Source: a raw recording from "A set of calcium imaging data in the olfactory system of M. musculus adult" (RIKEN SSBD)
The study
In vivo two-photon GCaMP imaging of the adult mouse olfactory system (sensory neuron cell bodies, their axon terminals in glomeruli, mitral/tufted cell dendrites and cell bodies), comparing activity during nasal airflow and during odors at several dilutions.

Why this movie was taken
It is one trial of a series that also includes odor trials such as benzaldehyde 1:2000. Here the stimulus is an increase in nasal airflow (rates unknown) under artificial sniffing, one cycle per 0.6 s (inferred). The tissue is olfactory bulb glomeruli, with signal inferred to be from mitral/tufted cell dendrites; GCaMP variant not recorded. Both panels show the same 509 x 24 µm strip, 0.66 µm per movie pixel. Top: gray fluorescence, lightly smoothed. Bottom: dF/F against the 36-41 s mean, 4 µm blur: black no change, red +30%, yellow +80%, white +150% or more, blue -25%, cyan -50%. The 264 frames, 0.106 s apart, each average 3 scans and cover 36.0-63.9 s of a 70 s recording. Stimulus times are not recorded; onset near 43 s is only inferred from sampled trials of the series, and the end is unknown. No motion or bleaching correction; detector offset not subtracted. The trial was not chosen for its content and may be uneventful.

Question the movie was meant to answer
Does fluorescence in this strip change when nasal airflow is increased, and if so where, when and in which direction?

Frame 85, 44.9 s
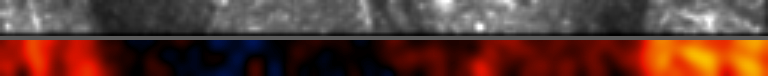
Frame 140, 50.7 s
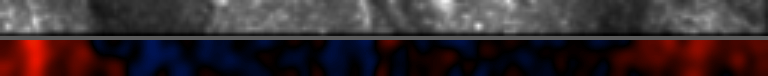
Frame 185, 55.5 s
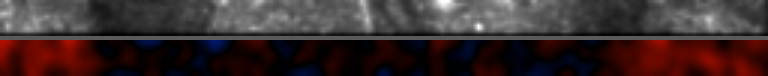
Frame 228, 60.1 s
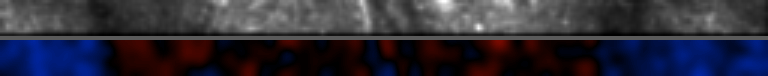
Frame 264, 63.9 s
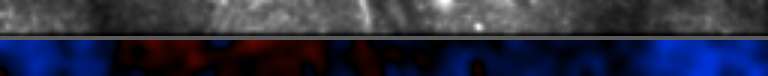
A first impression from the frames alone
The glomeruli most excited by airflow then stay below their pre-stimulus level for more than 7 s. Seen: both end glomeruli pass from pulses above reference (last crest about 55.9 s) to a sustained level roughly 7-18% below reference, reached within about a second and still present at 63.9 s. Sniff pulses there are reduced, while the central glomerulus keeps baseline-size pulses. The loss follows the glomeruli that were driven most. Inference: adapted sensory axons, lasting presynaptic inhibition, or a slow potassium or inhibitory after-effect in the tufts could hold down ordinary sniff-driven input. A long after-state following a mechanical, odorless stimulus would affect how the next sniffs or odors are encoded. Stimulus timing is inferred and this is one trial.

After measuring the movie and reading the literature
Airflow-driven glomeruli stay dim after the airflow response
In one trial, the two patches of mouse olfactory bulb that brightened most during a presumed rise in nasal airflow fell below their starting level when the response ended and stayed there, with weaker sniff-by-sniff pulses, for at least 6 to 7 seconds, while four neighbouring patches did not.

Missing tests come first. There is no second airflow trial, flow log, sensory-terminal imaging or structural channel, so cause and site are untested. The one comparison available, benzaldehyde in the same strip, mostly does not reproduce the effect: 0 of 4 driven regions shows the deep state with clearly reduced pulses.

What is seen is clear. Mitral/tufted tufts (inferred) carry a calcium pulse on every artificial sniff. In 2 of 6 regions, at the two ends of the strip, the presumed airflow increase evokes peaks of +69% and +44% that decay to about +11%. At about 56 s both fall with time constants of 0.7-0.9 s to -13.5% and -11.4%. All 10 of 10 later sniff cycles in each lie below every pre-stimulus cycle, whichever part of the baseline is used as reference. Crests lie below the old troughs. Pulses nearly halve, or fall by a third after correcting for the lower mean, while region C keeps its pulses. There is no resolved recovery by 63.9 s.

Averaging and blur cannot create this; offset handling alters only its depth. Excerpting matters more: only 7 s of baseline are shown, and the end is missing. In-plane drift is negligible, but local depth, vascular or pH effects on the mean are not excluded.

Several measurements oppose a simple 'more drive, deeper after-state' rule. Region C had a late response close to that of the end regions (+9.2 against +10.7%) but ended at +4.0%. Under benzaldehyde the right region peaked at +58% and ended at -1.8%; region A, still at +46% late, became low only after about 60.5 s; a small strip ended at -3.5%. Slow unexplained falls of 9-10 points also occur there, and both end regions had slight downward baseline trends. Suppressed regions ended raised (+6.5, +13.0%), which hints at a circuit or input rebound.

Adaptation of airflow-sensitive input remains the best explanation (about 0.45, inferred), ahead of lower flow after the pulse, bulb inhibition and slow state change. The first reader's observation is confirmed; its mechanism is only plausible.

The nearest paper opened, PMC4585128, reports largely peripheral habituation after prolonged odor. PMC8474650 reports that most output glomeruli return to baseline after odor. What may be new is a sub-baseline, low-pulse state after odorless airflow, seen in two regions of one trial. The probable source, Iwata et al. 2017, was not readable and may plot it. I rate this a new case of a known kind, modest in interest until repeated.

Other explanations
1. Flow returned below its starting rate: about 0.17. For: no flow log, and L and R are the most airflow-sensitive, so they would fall most. Against: C keeps its pulses (4.93 to 5.50) and +4% level. Not excluded.
2. Bulb after-inhibition or tuft after-hyperpolarisation: about 0.17. For: off and post-suppression types occur in output and not input (PMC8474650); in benzaldehyde, suppressed C and B later sit at +13.0 and +6.5%. Against: no input imaging to separate it.
3. Slow state or baseline change, or a 36-43 s window that was itself elevated: about 0.13. For: L and R pre-slopes -0.4 to -0.5 %/s gray extrapolate to -9.5 and -12.4 at 60.5 s (1.1-1.3 SE); benzaldehyde L and A drop up to 8.6 and 10 points after 59 s without a known stimulus. Against: the paired fall is locked to the offset, and the deficit survives the choice of baseline window. Nothing before 36 s is visible.
4. Depth shift, vascular, pH or bleaching: about 0.08. Against: sharp regional limits, other regions not dim, pulse loss beyond proportional dimming. Local vascular, pH or depth effects on the mean remain untested.

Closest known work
Nearest opened: PMC4585128 (passages), mouse M/T GCaMP2; 30 s odor reduces later glomerular responses, attributed to the periphery, recovering by 6 min. Same: reduced responsiveness after drive. Left as possibly new: an odorless airflow trigger, a resting level below baseline, and weakened ordinary sniff pulses in the first seconds; seen in 2 regions of one trial.
PMC8474650 (passages): two-photon output glomeruli; 438/500 return to baseline after odor; rare off and off-then-suppressed types. Differs: odor.
PMC8059884 (passages): M/T suppression usually accompanies reduced glutamate drive, OSN adaptation among listed causes. Differs: no post-airflow state in passages read.
PMC13116878 (passages): basal glomerular calcium depends on nasal airflow; plugging a nostril lowers it. Also fits the lower-flow rival.
PMC3027679 (passages): rat, deodorised airflow patterns M/T firing; no lasting after-state in passages read.
PMC3610170 (passages): M/T habituation across sniffs.
PMC3578271 (passages): off and inhibited juxtaglomerular cells.
PMC6397952 (passages): M/T responses to concentration steps.
PMC5719977 (opened, no match to the find terms; abstract): mitral adaptation to background odor.

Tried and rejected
Could processing have made it? Averaging 3 scans and 4 µm blur cannot produce a 7 s, region-limited shift or remove pulses in two regions while C keeps its own. The offset left in dF/F shrinks depth and possible gray-level clipping enlarges it (-13.5 vs -19.8% in R), without changing sign. Excerpting does limit it: 0-36 s and 64-70 s are absent, so true resting level and recovery are unknown.
Rejected: mere loss of pulses around a fixed floor (crests below old troughs); uniform bleaching; in-plane drift; baseline-window choice as sole cause.
Rejected as a rule: more drive gives a deeper after-state. Against it: C and strp in this trial; L and R, and A immediately after odor, in benzaldehyde. The bin-wise r of -0.90 in this trial is carried largely by L and R, and bins within a glomerulus are not independent.
Not rejected: lower post-stimulus flow, slow state, local depth, vascular or pH effects.
Positive control: the same fits find larger pulses during airflow and near-loss in C during benzaldehyde.
Step control: in the short pre-stimulus span the largest 2.6 s-spaced fall was 6.8 points in R and 2.7 in L, versus 20.5 and 19.3 at offset; this includes the end of the response itself, so it shows timing and not undershoot.

